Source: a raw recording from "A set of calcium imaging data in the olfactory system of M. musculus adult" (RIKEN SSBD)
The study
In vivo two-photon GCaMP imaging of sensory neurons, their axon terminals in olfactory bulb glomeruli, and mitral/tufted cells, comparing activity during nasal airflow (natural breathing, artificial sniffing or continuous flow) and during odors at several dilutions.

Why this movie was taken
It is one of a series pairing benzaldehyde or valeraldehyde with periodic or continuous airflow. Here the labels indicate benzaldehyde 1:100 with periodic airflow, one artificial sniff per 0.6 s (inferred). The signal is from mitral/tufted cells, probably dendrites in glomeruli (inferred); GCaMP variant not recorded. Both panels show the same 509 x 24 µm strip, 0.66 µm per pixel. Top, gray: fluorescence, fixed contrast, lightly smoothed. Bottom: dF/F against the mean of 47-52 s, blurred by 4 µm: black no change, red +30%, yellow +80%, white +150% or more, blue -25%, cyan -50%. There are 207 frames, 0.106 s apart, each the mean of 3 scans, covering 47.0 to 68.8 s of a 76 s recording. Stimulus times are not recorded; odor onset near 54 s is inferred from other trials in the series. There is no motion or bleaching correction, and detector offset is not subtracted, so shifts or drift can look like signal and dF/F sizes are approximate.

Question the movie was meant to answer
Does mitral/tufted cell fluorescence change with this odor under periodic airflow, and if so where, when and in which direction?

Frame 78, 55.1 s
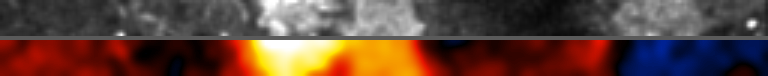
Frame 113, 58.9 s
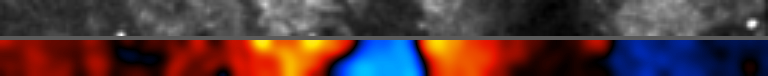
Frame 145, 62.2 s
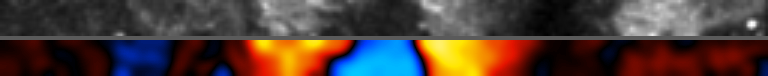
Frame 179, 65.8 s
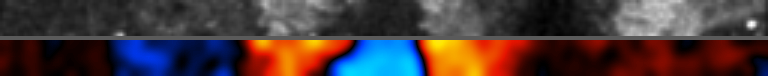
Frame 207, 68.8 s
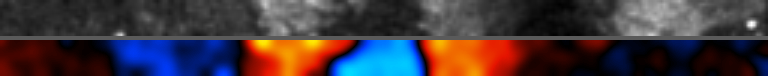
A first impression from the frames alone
At 61.0 s the outer glomeruli switch state at once while the centre carries on. Seen: around 61.0 s the brightest tuft's bursts regain positive peaks, farther dendrites overshoot to about 30% and the outermost end drops, within a few frames. The middle tuft stays silent and its two flanking territories stay raised for nearly 8 s. Inference: two processes with different time constants. Fast release could be the end of lateral inhibition or of odor antagonism at airflow-sensitive receptors; the slow part could be retained odor or lasting sensory depolarization. If lateral inhibition from the active centre caused the outer weakening, outer release is surprising while the central excitation remains high, which argues against a simple model in which central activity level alone sets outer suppression.

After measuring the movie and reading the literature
Odor's end frees some glomeruli; others stay locked
In two of two recordings from one mouse, when a benzaldehyde pulse of about six seconds appears to end, airflow-driven activity weakened by the odor recovers within about one artificial sniff in some smell-processing units, while a neighboring unit stays silent and two others stay elevated for at least another seven seconds; the cause is untested.

No valve, flow or odor trace, blank trial or sensory-terminal imaging exists, so cause and mechanism are untested. What follows rests on two benzaldehyde trials in one field, presumably one mouse.

Before odor, most glomeruli in this strip follow the artificial sniff every 0.60 s. Benzaldehyde divides them. One tuft keeps its rhythm at 0.57-0.58 amplitude with little phase change; farther dendrites are weakened and delayed; a middle glomerulus flashes and goes silent; two flanking territories rise and oscillate in near-antiphase.

About 6 s after onset, in 2 of 2 trials, the outer regions change within about one sniff. The tuft returns to 0.87-0.88 of its baseline amplitude. Farther dendrites overshoot to about +35%, though their rhythm stays reduced and delayed. These steps are several times larger than any other in the window, and the spatial profile agrees between trials at r = 0.99. The outermost end drops only just beyond its usual variation. The middle glomerulus stays near -70%, and seven seconds later the flanks keep 0.59-1.03 of their elevation.

The claim that the centre carries on needs correcting. The left flank's odor-time rhythm falls at the switch in 2 of 2 trials. The right flank steps up and flattens clearly in 107; in 106 the evidence is mixed, since several placebo tests were not passed. Thus it is the elevation and the silence that persist.

The switch is very probably odor offset: valeraldehyde gives ten peaks in 4 of 4 movies, and a 2.1 s later onset moves the last peak equally. After valeraldehyde at most a tenth of the elevation remains about 1 s after the pulse, so slow indicator does not explain the persistent centre. Frame averaging, blur and motion cannot create opposite steps in the same frames.

Reduced sensory drive slightly leads as the cause of the tuft's weakening, by analogy with glutamate imaging (PMC8059884). Lateral inhibition is not excluded: raised calcium need not mean firing, and inhibitors may lie outside the strip. The first reader's argument therefore disfavors only inhibition that follows mean central calcium. A flow change also needs a blank trial to exclude. Sensory depolarization block and retained odor remain rivals for the slow part.

The nearest opened paper (PMC13066794) already shows glomerulus-specific activity outlasting odors. What is left is a clean example of airflow rhythm recovering beside lasting silence and elevation. The likely source paper could not be opened and may already plot these trials.

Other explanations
1. Interglomerular inhibition ending at offset (0.3, tuft). For: glomerulus-specific and fast. Against: the flanks stay raised 7 s (2 of 2). That is weak, because sustained calcium need not mean firing, left-flank rhythm does fall at the switch, and inhibitors may lie outside a 24 um strip. The first reader's argument is therefore not secure; only inhibition that follows mean central calcium is disfavored.

2. Airflow falls during odor (0.1). For: tuft and farther dendrites shrink by similar ratios (0.58, 0.54), and in valeraldehyde the farther dendrites and left-flank columns also shrink (0.53-0.65). Against: the tuft grows 1.41-1.43 in valeraldehyde (though odor excitation could mask a drop); phase shift is 2-12 deg in the tuft but 52-59 deg in farther dendrites. Needs a blank trial, which is not available.

3. Indicator kinetics or saturation explain the persistent centre (<0.03). Against: after valeraldehyde, at most 0.10 of the elevation is left about 1 s after the pulse in 2 regions of 4 of 4 movies.

4. Motion, focus, bleaching, splice, averaging or excerpting (<0.02). Against: sub-pixel bead shift, no duplicates, opposite-sign steps, repeat with r = 0.99 spatial profile. The roughly 10% bead brightening is unexplained.

5. Spill between regions (minor). May carry the small residual right-flank rhythm; cannot make antiphase or a silent middle.

6. Retained benzaldehyde alone (0.25 for the slow part). Against as sole cause: other odor effects end within about one sniff. For: farther dendrites keep a 22-37 deg delay and the end stays somewhat raised. Not excluded.

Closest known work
NEAREST: PMC13066794 (opened): MT dendrite glomerular calcium in mouse, 5 s odors; distinct ON and OFF groups of glomeruli, anticorrelated, outlasting the odor. Same: glomerulus-specific activity after offset. Differs: no imposed airflow rhythm in the passages read; here the central pattern keeps its sign instead of inverting. Left as new: recovery of an airflow rhythm beside lasting silence and elevation in one strip, 2 of 2 trials.

PMC8059884 (opened): glutamate and calcium in MT tufts; suppression nearly always matched by glutamate suppression; some increases return slowly after offset. Same: fast and slow offset classes. Differs: airflow-rhythm silencing not seen in passages read.

PMC11908152 (opened): MT glomeruli, benzaldehyde included; high concentrations give excitation, suppression and non-monotonic responses, modelled by interglomerular inhibition. Passages read do not concern offset.

PMC3578271 (opened): OFF and inhibited juxtaglomerular neurons; OFF latency follows pulse duration. Different cells.

PMC7335155 (opened): odor-odor antagonism in sensory neurons, not odor against airflow.

PMC13116878 (opened): airflow contributes to basal glomerular activity. Context.

Abstracts only: PMC3610170, PMC6367436, PMC6597857, PMC6397952.

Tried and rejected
Rejected as causes: motion, saturation, duplicate frames; indicator kinetics; a fixed clock time; flow loss as sole cause (not conclusive without a blank). Tests that failed or were weak: right-flank automated departure in 106 and its peak-to-trough change; right-flank column placebo tests; end-region drop only just beyond other steps. The placebo windows include the rising phase near 58 s, which makes them strict for the right flank. Ten searches found no report of this exact pattern.

